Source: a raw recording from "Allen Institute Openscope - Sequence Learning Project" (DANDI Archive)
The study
Head-fixed mice on a running wheel passively watch three 2 s natural movie clips (A, B, C: greyscale close-ups of mice and their surroundings) while two-photon imaging records four visual cortical areas at two depths each. It asks whether cortical neurons come to predict a trained A-B-C sequence, and whether this is common to several areas.

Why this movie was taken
It is one excerpt of many, not chosen for its content, from a random-order session (clips and grey screen) 5 min in, with 3 earlier training sessions on record. Awake male mouse 690567, 148 days old, Cux2-CreERT2;Camk2a-tTA;Ai93; V1, 265 µm deep. GCaMP6f in upper-layer excitatory neurons brightens when a cell fires. Left: fluorescence. Right: same field, dF/F against each pixel's median in the clip, 0% black to +28% white; flickering speckle is noise. 142 frames, about 0.42 s apart, each averaging 4 raw frames and smoothed, so brief events are blurred; 1.21 µm per pixel. Motion-corrected by the authors. Mean running speed is 0 throughout. Onsets (s): B -1.3, grey 0.7, B 2.8, C 4.8, 6.8, grey 8.8, C 10.8, A 12.8, 14.8, C 16.8, 18.8, A 20.8, C 22.8, grey 24.8, B 26.8, A 28.8, 30.8, B 32.8, A 34.8, 36.8, B 38.8, A 40.8, 42.8, grey 44.8, A 46.8, B 48.8, A 50.8, C 52.8, B 54.8, 56.8, grey 58.8.

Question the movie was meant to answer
Which cells, if any, change in brightness, when, and does this relate to particular clips or the grey screen?

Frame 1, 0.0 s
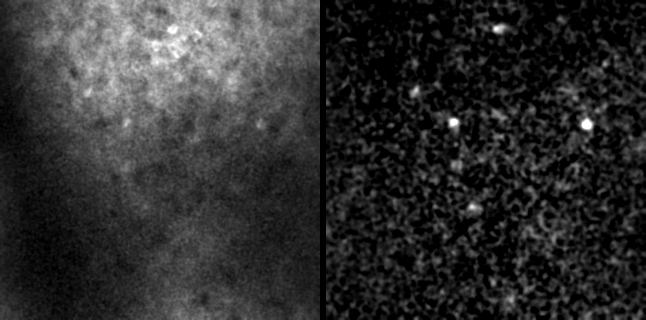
This is layer 2/3, possibly near its lower edge, of primary visual cortex in an awake mouse sitting still. Cux2-lineage excitatory neurons carry GCaMP6f here. Visual input reaches them largely through layer 4, along with local recurrent and feedback input. When one fires, calcium enters through voltage-gated channels and the sensor brightens within a fraction of a second, then dims over roughly a second as calcium is cleared. Firing in upper layers is typically sparse, so any one clip should recruit few cells. With the clips in random order, the test is whether the same cells return with the same clip, or with grey, rather than firing spontaneously.

Clip B has been on for about 1.3 s. Two compact, soma-sized spots are well above their own medians, one left of centre and one farther right, and both match small bright bodies in the fluorescence view. Weaker rises, including one near the ring-shaped cells at the top, suggest a few more active cells. The rest of the population is near baseline. The diffuse glow is probably mostly neuropil, and the dim lower and left regions may lie under vessels or be poorly lit, so quiet there is less certain. These cells may be answering B, but one moment cannot separate that from spontaneous firing.

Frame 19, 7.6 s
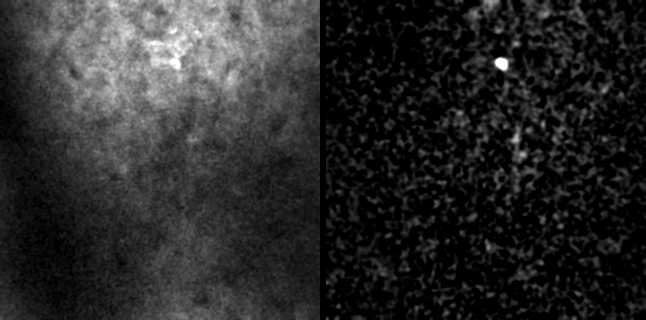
Firing stays sparse and passes from cell to cell, usually one to three at a time, with none clearly tied to a clip. The two cells active at 0.0 s fade by 0.8 s, as B ends, consistent with calcium clearance after a short burst. The top cell behaves differently: it is strong late in B at 0.4 s, falls to baseline 0.6 s into grey, then fires again from 1.7 s and stays high to 2.9 s, as the next B starts. Its longest activity is therefore in grey, and it is not exclusive to B. When B returns, about five cells rise modestly at 3.4 s and one in the upper right is strong at 3.8 and 4.2 s, while the first pair is not. The diffuse signal climbs through the middle of B and collapses by 4.6 s; neuropil driven by B could do this, but so could stray light from a brighter screen.

The first C leaves almost every cell quiet from 4.6 to 6.7 s. At 7.6 s, 0.8 s into its repeat, one cell in the ring-shaped cluster fires strongly. A faint beaded line below it is probably an active neurite, whose parent cell is unclear.

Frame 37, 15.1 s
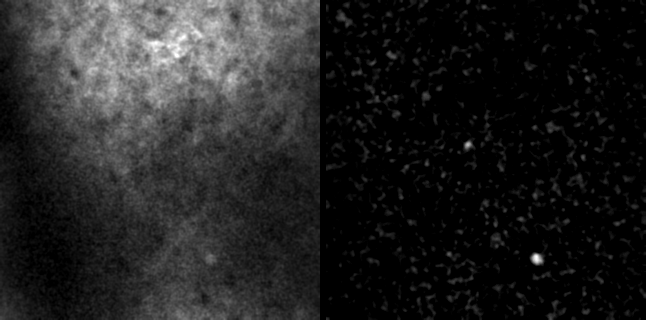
The ring-cluster neuron fires again, but in grey, which argues against it as a clip C cell. Its first burst lasts from 7.6 to 8.4 s and has gone by 8.8 s. It is next strong at 10.5 s, 1.7 s into grey and before C appears; the weaker signal in the same place from 10.9 to 11.8 s is mainly that calcium decaying into C, perhaps prolonged by further spikes.

Grey holds the strongest activity of this stretch. Two lower-right cells are active 0.9 s in, at 9.7 s, and about six cells at 10.1 s. Among them is the top cell, moderately active at 10.1 and 10.5 s, so it has now fired in the second half of both grey periods. With no clip on, this is probably spontaneous or recurrent, though a late response to C's offset is possible.

Neighbours in the lower right fire in turn: one in grey, another in C at 11.4 s, and a third at 14.7 s, 1.9 s into the first A, staying high at 15.1 s as A repeats. The first A also shows single cells at 13.0 and 13.9 s and one at the far upper left by 14.3 s.

The diffuse signal is also high in grey at 10.1 s, so a rise is not exclusive to B.

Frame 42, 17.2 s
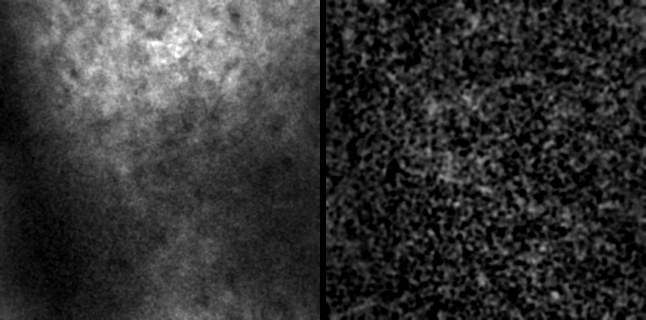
One lower-right neuron has now fired around the end of both A presentations. It was active from 14.7 to 15.1 s, as the first A gave way to its repeat. It is near background from 15.6 to 16.4 s, apart from a faint rise at 16.0 s, and is strong again in the same place at 16.8 s, as the repeated A ends. C has only just begun, too early to have driven this rise, so drive from late A content is a fair reading, though two spontaneous bursts would look the same. By 17.2 s only a trace remains.

Such losses within one frame are steep, but brief bursts in this field commonly lose more than half their signal in 0.4 s, and the outlines of inactive tissue hold steady. Calcium clearance is therefore enough to explain them.

The whole field dims in A at 15.6 and 16.4 s and brightens at 17.2 s, 0.4 s into C. The dimmest regions take part, so screen light reaching the detector is a plausible cause beside neuropil.

The ring-cluster neuron is not clearly active this early in C.

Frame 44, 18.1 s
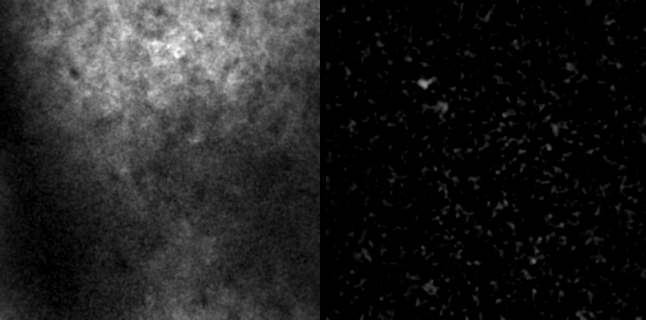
The ring-cluster neuron gives no response to this C, leaving it with one clear burst in four Cs and another in grey. At the moment of its one C burst, 0.8 to 0.9 s after onset, it stays near its median, and it is still quiet at 18.1 s. That is no evidence for C tuning, and spontaneous bursting fits better.

Instead, one upper-left neuron brightens moderately at 18.1 s, 1.3 s into C, with a fainter rise just below and to its right, probably a neighbour or part of its processes. A neuron right of centre shows a weak rise at 17.7 s that fades at once. Late content in the clip could drive either, as could spontaneous firing.

The broad rise at 17.2 s is largely gone one frame later, and the field is dark by 18.1 s. The earlier Cs also brightened in their first 0.4 to 0.8 s and then faded, so this swing follows the clip. It reaches regions with little labelled tissue, so changing screen light may contribute as well as neuropil.

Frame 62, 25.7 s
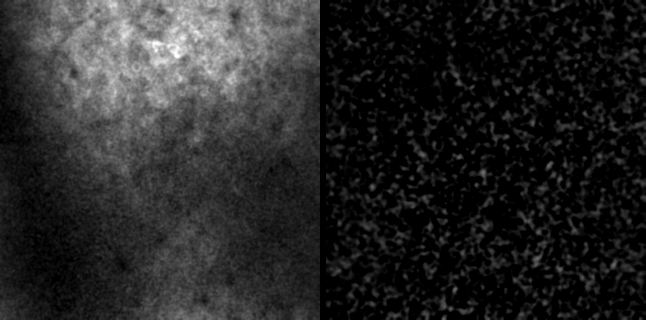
Sparse firing keeps shifting between cells and is as clear in A as in C. A neuron right of centre fires at 18.9 s, just as C repeats, stays high at 19.4 s and returns at 21.0 s, 0.2 s into A, so it follows neither clip. At 21.0 s an upper-left neuron is also strong and a lower one rises; the upper-left cell stays high at 21.5 s, is lost by 21.9 s and rises again in the same place at 23.1 s, 0.3 s into C. Its two bursts fall early in different clips, so a change of clip could drive it, as could spontaneous firing. It lies about 15 µm from the cell active at 18.1 s, so it is probably a neighbour. Other single cells appear at the top edge late in C at 18.5 s and at the far upper left at 23.6 s.

The ring-cluster neuron stays silent through both Cs. Grey is quiet to 25.7 s, but only 0.9 s of it has passed, and the earlier grey burst peaked 1.3 s in.

The field again brightens early in each C and dims in A at 21.5 s. This repeats too regularly to be random drift; clip-locked neuropil or screen light would explain it.

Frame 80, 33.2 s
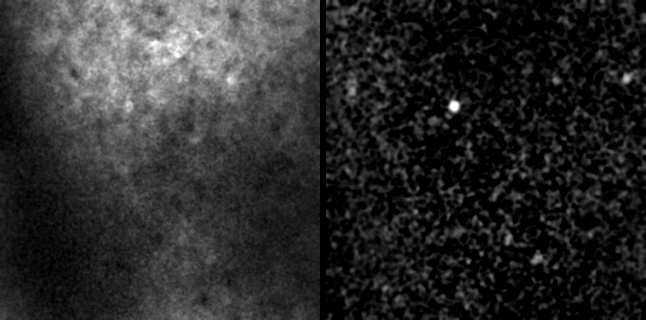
The top neuron fires late in grey for the third time running, the best sign so far of activity linked to a stimulus period. It is quiet at 25.7 s, strong at 26.1 and 26.5 s, 1.3 to 1.7 s into grey, and fading as B begins at 26.9 s. It had also fired in the second half of the two earlier greys. Delayed firing once the clips stop would fit, but it was active late in B at 0.4 s too, so spontaneous bursting remains possible.

The rest of this stretch is nearly silent until late in the repeated A. An upper-right neuron is strong at 32.4 s. At 32.8 s, as A gives way to B, two lower cells fire; one is the lower-right neuron that fired at the ends of the first two As. By 33.2 s, 0.4 s into B, both have mostly faded and a left-of-centre neuron fires strongly. It was quiet 0.4 s earlier, so an early response to B is possible. It lies about 20 µm from the left-of-centre cell of 0.0 s, so it is a different neuron.

The field brightens in mid-B and dims in both As, so the diffuse signal differs between clips instead of rising at every onset.

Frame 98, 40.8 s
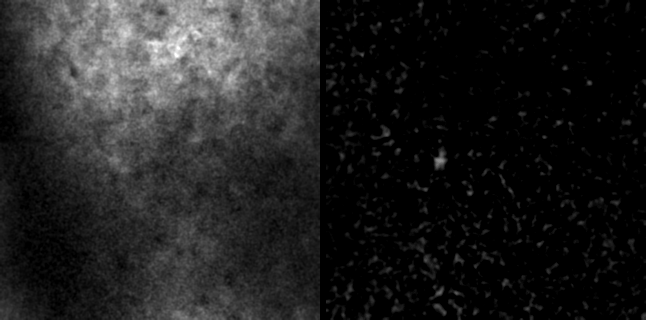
Two neurons now fire repeatedly where one clip gives way to another, while most activity still moves between cells. The left-of-centre neuron rises at 34.5 s, 1.7 s into B, peaks at 34.9 s as A starts, and rises again at 40.8 s, as the next B ends. A faint rise in the same place at 28.6 s also came late in B, so late B content is a plausible drive. However, it fires strongly at 36.6 s too, late in an A, and its weak signal at 37.0 s is that burst decaying, so it is not exclusive to B.

The lower-right neuron fires strongly at 37.0 s, 0.2 s after an A ends. With 32.8 s, all its clear bursts fall around the end of an A, four of the seven so far. Late A content could drive this, and its weak signal in B at 33.2 s was decay.

The cell strong at 33.2 s is gone one frame later and stays quiet at 39.5 s in the next B, which weakens it as a B cell. Other single cells fire at 34.5 s in the top cluster, 37.4 s at the top, 38.3 s at the upper edge and, as a pair, 39.5 s in B. None fires clearly at 35.8 s.

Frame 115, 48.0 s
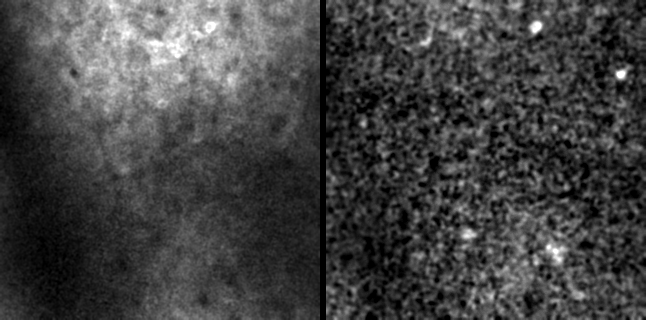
A group of neurons again fires soon after a clip gives way to grey. At 45.4 s, 0.6 s into grey, about five scattered cells are active, one in the ring-shaped cluster and one at lower left with a faint process, probably a dendrite. The strongest stays high to 46.3 s, and by 46.7 s only faint traces remain, as expected from calcium clearance. This recalls the 10.1 s burst, but different cells take part, and the top neuron, which fired late in the first three greys, is silent throughout this one. Grey therefore does not dependably recruit it.

The A presentations recruit different cells. None fires clearly at 42.1 s; as that A ends at 42.9 s a lower neuron is strong and the lower-right cell weakly active. A top-cluster neuron fires at 43.3 s, the same one as at 34.5 s in B. At 48.0 s, 1.2 s into the next A, its neighbour and a far upper-right neuron fire strongly.

The diffuse rise at 48.0 s breaks the usual dimming in A. It is strongest where tissue is brightest, unlike the usual clip-locked swings, so a surge of neuropil activity, perhaps from a change in cortical state, is likely.

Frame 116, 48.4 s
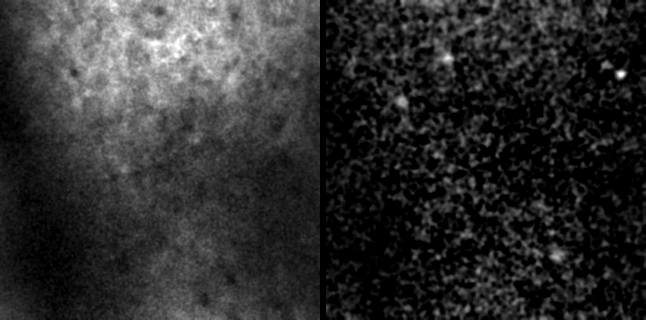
The population turns over quickly late in A, and falling calcium is enough to explain it. The far upper-right neuron stays strongly bright 1.6 s into A, so it is probably still firing. The top-cluster neuron, equally strong 0.4 s earlier, drops to background; brief bursts elsewhere in this field often fall as steeply, and the outlines of the inactive tissue do not change between these moments, so nothing points to a shift in imaging depth.

Two cells in the upper left, near baseline at 48.0 s, are now moderately active. Late A content could drive them, as could spontaneous firing; the lower of the two was also briefly active late in the previous A, at 44.2 s. The lower-right group persists as a fainter, smoother spot, while its lower-middle companion is lost.

The diffuse signal has fallen from its 48.0 s peak but remains raised in the best-labelled tissue, while the dimmest regions are back to their usual level. That favours waning neuropil activity over a change in screen light, and a change in cortical state remains a plausible source.

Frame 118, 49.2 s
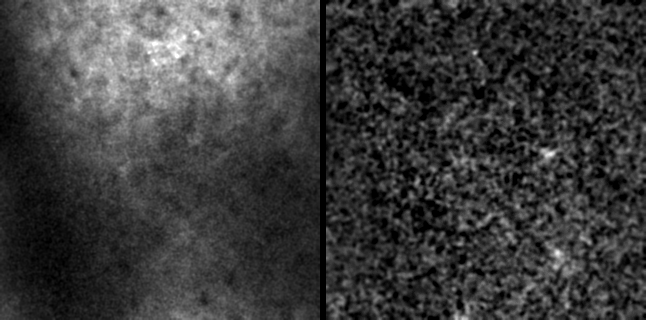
The neurons active late in A go quiet as B takes over. The far upper-right neuron, strong at 48.4 s, weakens at 48.8 s and is nearly gone by 49.2 s, a stepwise fall that fits calcium clearance after its firing stops. The two upper-left cells also fade, the lower one first.

A central spot appears only at 48.8 s, as B starts, too early for B to have driven it. By 49.2 s, 0.4 s into B, a neuron right of centre and another at the bottom edge are newly active, with a small spot near the top that may be a neurite. An early B response is possible, but the strong left-of-centre cell from the same moment of B at 33.2 s does not return, so B does not recruit a fixed early set.

The lower-right group spans the change from A to B. The diffuse signal climbs again by 49.2 s, as it has in earlier Bs, and the dim regions rise with the rest. Clip-locked screen light or neuropil drive explains that rise without any change of depth.

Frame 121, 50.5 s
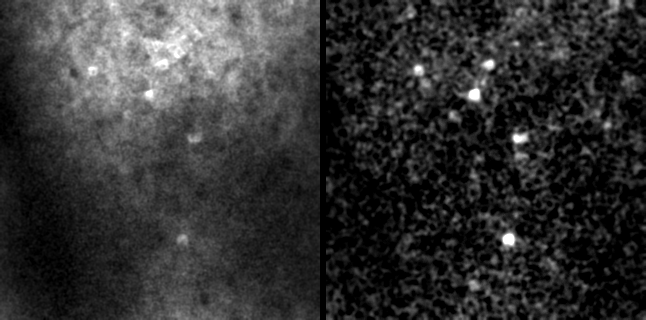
The population fires more broadly midway through B than at any earlier moment. At 49.6 s, 0.8 s into B, about ten scattered soma-sized spots are active, few of them bright 0.4 s earlier. B content may recruit them, but B at 39.5 s, 0.7 s in, gave only two. Since 48.0 s the best-labelled tissue has also been unusually bright, so a more excitable state probably contributes.

Membership then turns over. Activity just right of centre stays strong through 50.5 s, by then as a crescent around a dark nucleus, probably from sustained firing in one cell with an adjacent one active at first. Most others fade by 50.1 or 50.5 s. At 50.5 s, 1.7 s into B, a ring-cluster cell, its neighbour below, an upper-left neuron and a lower-middle neuron are newly active. The ring-cluster cell is the one that fired in grey at 45.4 s, not the top-cluster cell of late B at 34.5 s, and the lower-middle cell last fired at 32.8 s, as B began. None of the new cells was active late in the earlier Bs, so any drive from late B is conditional on something else, such as state.

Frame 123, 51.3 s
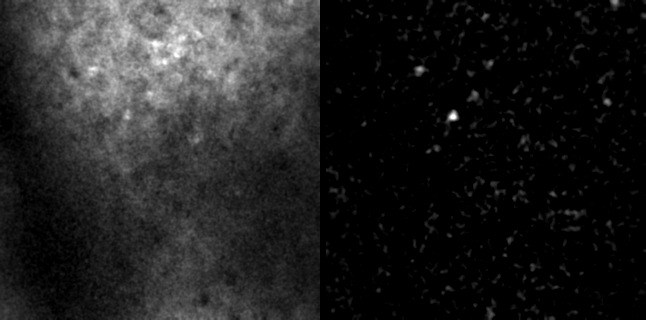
The late-B ensemble fades as A takes over, and firing passes to other neurons. The lower-middle cell and the one right of centre are lost by 50.9 s; the ring-cluster cell and its neighbour below weaken then and are largely gone by 51.3 s. The outlines of the tissue hold, so calcium clearance explains these losses. The upper-left neuron outlasts them, still visible at 51.3 s.

Two neurons at the upper-right edge are strongest at 50.9 s, about 0.1 s into A; the outer one was already rising at 50.5 s, so late B drive or spontaneous firing is likelier than a response to A. By 51.3 s it is weaker and its companion is gone. A left-of-centre neuron, active weakly since late B, is then the one strong cell, 0.5 s into A. It lies within a few micrometres of a cell active at 49.6 s, so it is probably the same one, and is far from the cell that marked earlier changes from B to A.

The field dims sharply by 51.3 s, as in other As, and the raised signal of the best-labelled tissue also ends. The first part is clip-locked; the second suggests that the surge of the last 3 s has passed.

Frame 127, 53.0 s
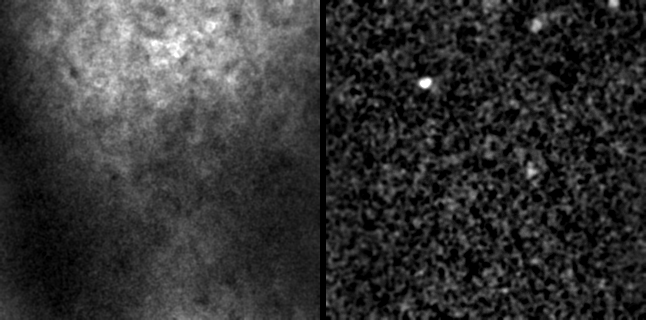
A small set of neurons fires late in A, more than at similar moments of A at 35.8 and 42.1 s, so either A's content drives them unreliably or network state decides the response. As the left-of-centre cell fades, a central upper neuron fires strongly at 51.7 s, 0.9 s into A, and peaks at 52.2 s. Its outline is a ring at first, as expected of sensor excluded from the nucleus. The lower-right neuron that earlier fired around A's end rises and peaks with it, this time 0.9 to 1.4 s into the clip. One near the lower-left edge joins at 52.2 s.

By 52.6 s the lower-right cell is lost and the central one weaker. Short bursts in this field often lose most of their signal in one frame, so clearance suffices. An upper-right cell that dips and returns at 53.0 s may have fired twice.

An upper-left neuron, active at 52.6 s and still strong at 53.0 s, began before C, so late A drive or spontaneous firing is likelier. It is the cell that fired late in C at 18.1 s and in B at 50.1 s, so it follows no one clip. The diffuse rise early in C matches earlier Cs.

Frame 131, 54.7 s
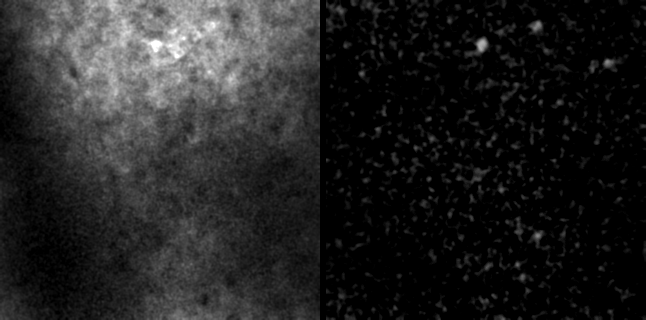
Most of this C passes with little firing, and two neurons become active only late in the clip. The upper-left neuron and its weaker companions from 53.0 s have almost all gone by 53.4 s, and 1.1 s into C the population is nearly silent. The tissue keeps its outline through this change, so calcium clearance after short bursts is the simplest explanation.

At 54.3 s, 1.5 s into C, a cell in the ring cluster and a lower-right neuron fire strongly. The cluster cell's body brightens in the fluorescence view too, and it persists at 54.7 s as the lower-right cell fades. Late content in C could drive them, but neither has fired late in C before. The cluster cell lies more than 20 µm from its neighbours that fired at 7.6 and 50.5 s, so it is a different neuron. The lower-right one matches the site active at 11.4 s, 0.6 s into an earlier C, but at a different moment of the clip. C tuning therefore gains little support. The neuron near the top returns in place at 54.7 s.

The diffuse signal fades over more than a second, as it did after the early peak in earlier Cs, so it follows the clip.

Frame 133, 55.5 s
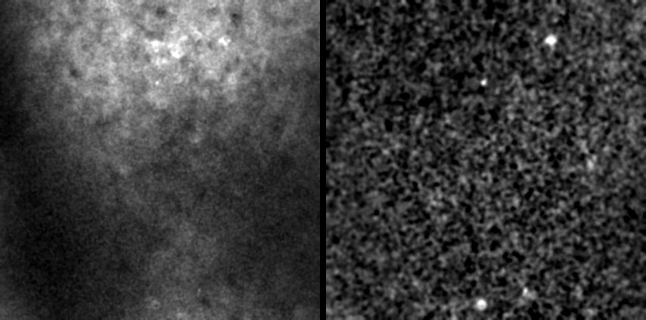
Firing passes from the late-C neurons to a different small set as B takes over. By 55.1 s, 0.3 s into B, the ring-cluster neuron is nearly gone and the one near the top is faint. The cluster's outline barely changes, so calcium clearance probably explains the loss.

At 55.5 s, 0.7 s into B, an upper-right neuron near the one fading at the top and another at the bottom edge are newly strong, with a third, weaker cell farther right in the lower field. This delay suits a B-driven response. The bottom-edge cell lies about 30 µm from the one that brightened early in the previous B, at 49.2 s, so it is a different neuron, and the broad burst of 49.6 s is not repeated. A spot below the cluster looks too small for a soma and may be a neurite; a spot of the same size stood in the same place at 49.6 s, 0.8 s into the previous B, making it the one feature shared by the two moments.

The diffuse signal climbs over both steps, as in every B so far. The rise is shared by dim regions, so it is clip-locked screen light, neuropil drive or both.

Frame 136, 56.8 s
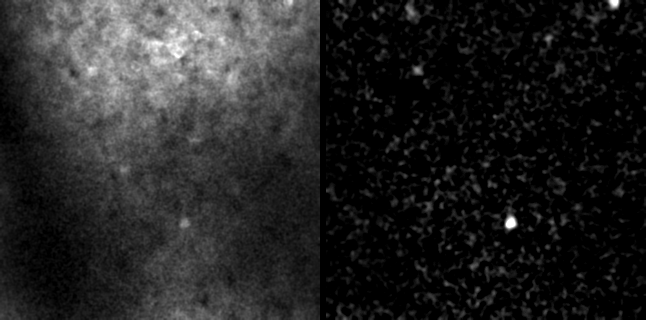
Late in B, firing passes to a new small set of neurons, some of them at sites that were active at the same moment of the previous B. The upper-right neuron stays strong at 56.0 s, 1.2 s into B, then fades to a trace, as expected of calcium clearance after sustained firing. The bottom-edge pair is lost within one frame, steep but not unusual for brief bursts here.

At 56.4 s, 1.6 s into B, a lower-middle neuron fires strongly, and its body brightens in the fluorescence view. It lies almost 20 µm from the lower-middle cell of 50.5 s, so it is a neighbour and not a repeat. Two weaker upper-left cells do match sites active at 50.5 s, 1.7 s into the previous B. The neuron at the upper-right edge, also active around the end of that B, rises at 56.4 s and strengthens by 56.8 s, before the repeated B can drive it. Late B content could explain these three matches, but the ring-cluster cell of 50.5 s does not return, and the same sites were silent late in the Bs before 48 s.

The diffuse signal falls as these somata stay bright, as it does at the end of every B, so it does not simply sum their firing.

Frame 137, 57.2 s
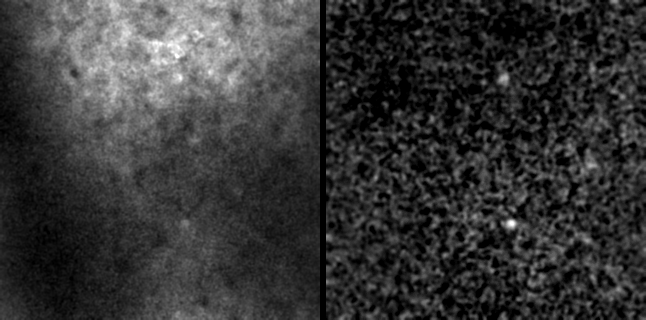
The late-B firing is dying away as B repeats, and no strong new ensemble appears 0.4 s into the clip. The lower-middle neuron stays active but is weaker and smaller, consistent with calcium being cleared after firing late in the previous B. The upper-right edge neuron falls from strong to a faint trace and both upper-left cells are lost within one frame. The drop is steep, but brief bursts elsewhere in the field decline as fast, and the outlines of inactive tissue stay put, so there is no sign that these cells moved out of view.

Only a faint spot just below the ring cluster is new, with a still weaker one at right. The first matches a body that brightens in the fluorescence view, so a neuron there is probably starting to fire. Strong early-B cells like those at 33.2 and 49.2 s do not return, arguing against reliable B-onset responses here.

The diffuse signal rises again, as at this moment of earlier Bs. Because it follows the clip so regularly and includes the dim regions, changing screen light is at least as likely as neuropil drive.

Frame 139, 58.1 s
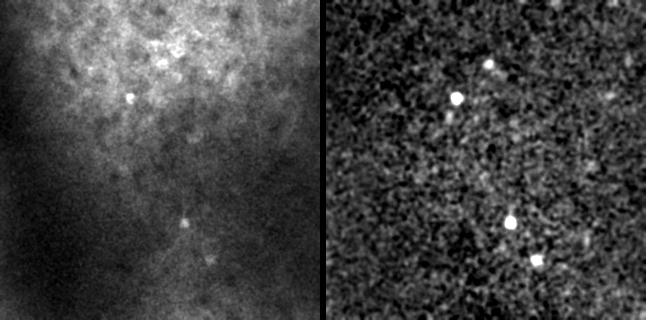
Firing builds again midway through the repeated B, and the lower-middle neuron repeats its late-B activity. Its calcium falls by about half by 57.6 s, then is strongly raised in the same place at 58.1 s, 1.3 s into B, with a short process above it that is probably a proximal dendrite. It was also strong 1.6 s into the previous B, so late-B drive is plausible, although it has fired in only these two Bs and spontaneous bursting remains possible.

The neuron below the ring cluster strengthens at 57.6 s with a clear ring-shaped body, so its earlier rise was firing; it fades by 58.1 s while a cluster neighbour, the cell active at 50.5 s, stays high. Left of centre, one neuron, probably the cell of 49.6 s, fires at 57.6 s, 0.8 s into B as before. It then weakens as another just above it fires strongly. The second lower neuron active at 58.1 s is the lower-right cell that earlier fired around the end of several As, so it too is not exclusive to one clip. Part of the set thus repeats the B of 48.8 s, and part does not.

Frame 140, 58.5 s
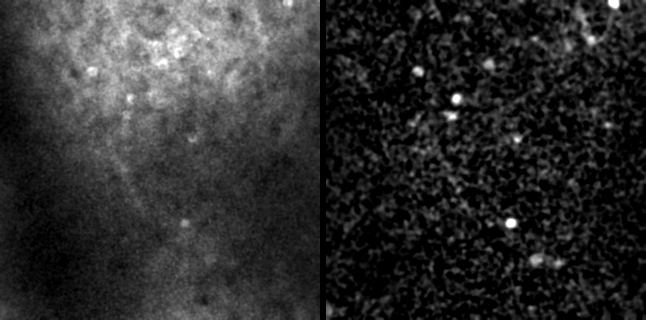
Late B again recruits a partly familiar set of neurons, the strongest repetition in the movie so far. At 1.7 s into the clip, cells are active at no fewer than six sites that were active at 50.5 s, also 1.7 s into B: the upper-right edge, upper left, ring cluster, left of centre, just right of centre and far right. The edge and upper-left cells also fired at the end of the B in between. The lower-middle neuron stays strong, repeating 56.4 s, but it is not the lower-middle cell of 50.5 s, which is silent, as is the strong cell that lay below the ring cluster then.

Shared drive from late B is the simplest reading of the match in timing. Yet none of these six sites stood out late in the Bs from 2.8 to 38.8 s, and overall firing has been higher since 48 s. Content may therefore be reaching these cells only in a more excitable state, or a loosely recurring group may be firing on its own.

The left-of-centre pair continues, and a long, thin process, probably a dendrite, lights up below it. It follows a line faintly visible at other moments, so calcium entering an active dendrite explains it.

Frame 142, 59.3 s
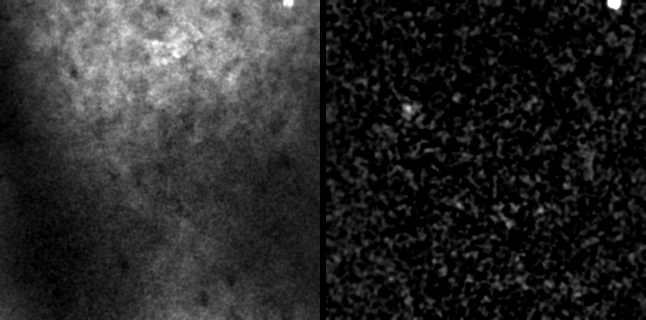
As B gives way to grey, the late-B ensemble fades except for one neuron. The upper-right edge cell, already active late in B, brightens further in both views through 59.3 s, 0.5 s into grey, so sustained firing is likely. The lower-middle, upper-left and left-of-centre cells fade sharply by 58.9 s and leave at most traces at 59.3 s, as calcium clearance predicts. One weaker upper-left spot is new.

Grey this time brings no broad burst, unlike 0.6 s into grey at 45.4 s, so offset to grey does not reliably recruit this population. The movie ends too soon to show whether the top neuron, which fired 1.0 to 1.3 s into the first three greys but not the fourth, would have returned.

Overall, activity is sparse and shifting, with a few candidates and no dependable cell. The top neuron favours late grey. The lower-right neuron fired around the end of five of eleven As, but also in mid-A and late B. A group including the edge and upper-left cells fired late in the last three Bs, and not in earlier ones. Few repeats and a rise in overall activity late in the movie leave tuning unproven.

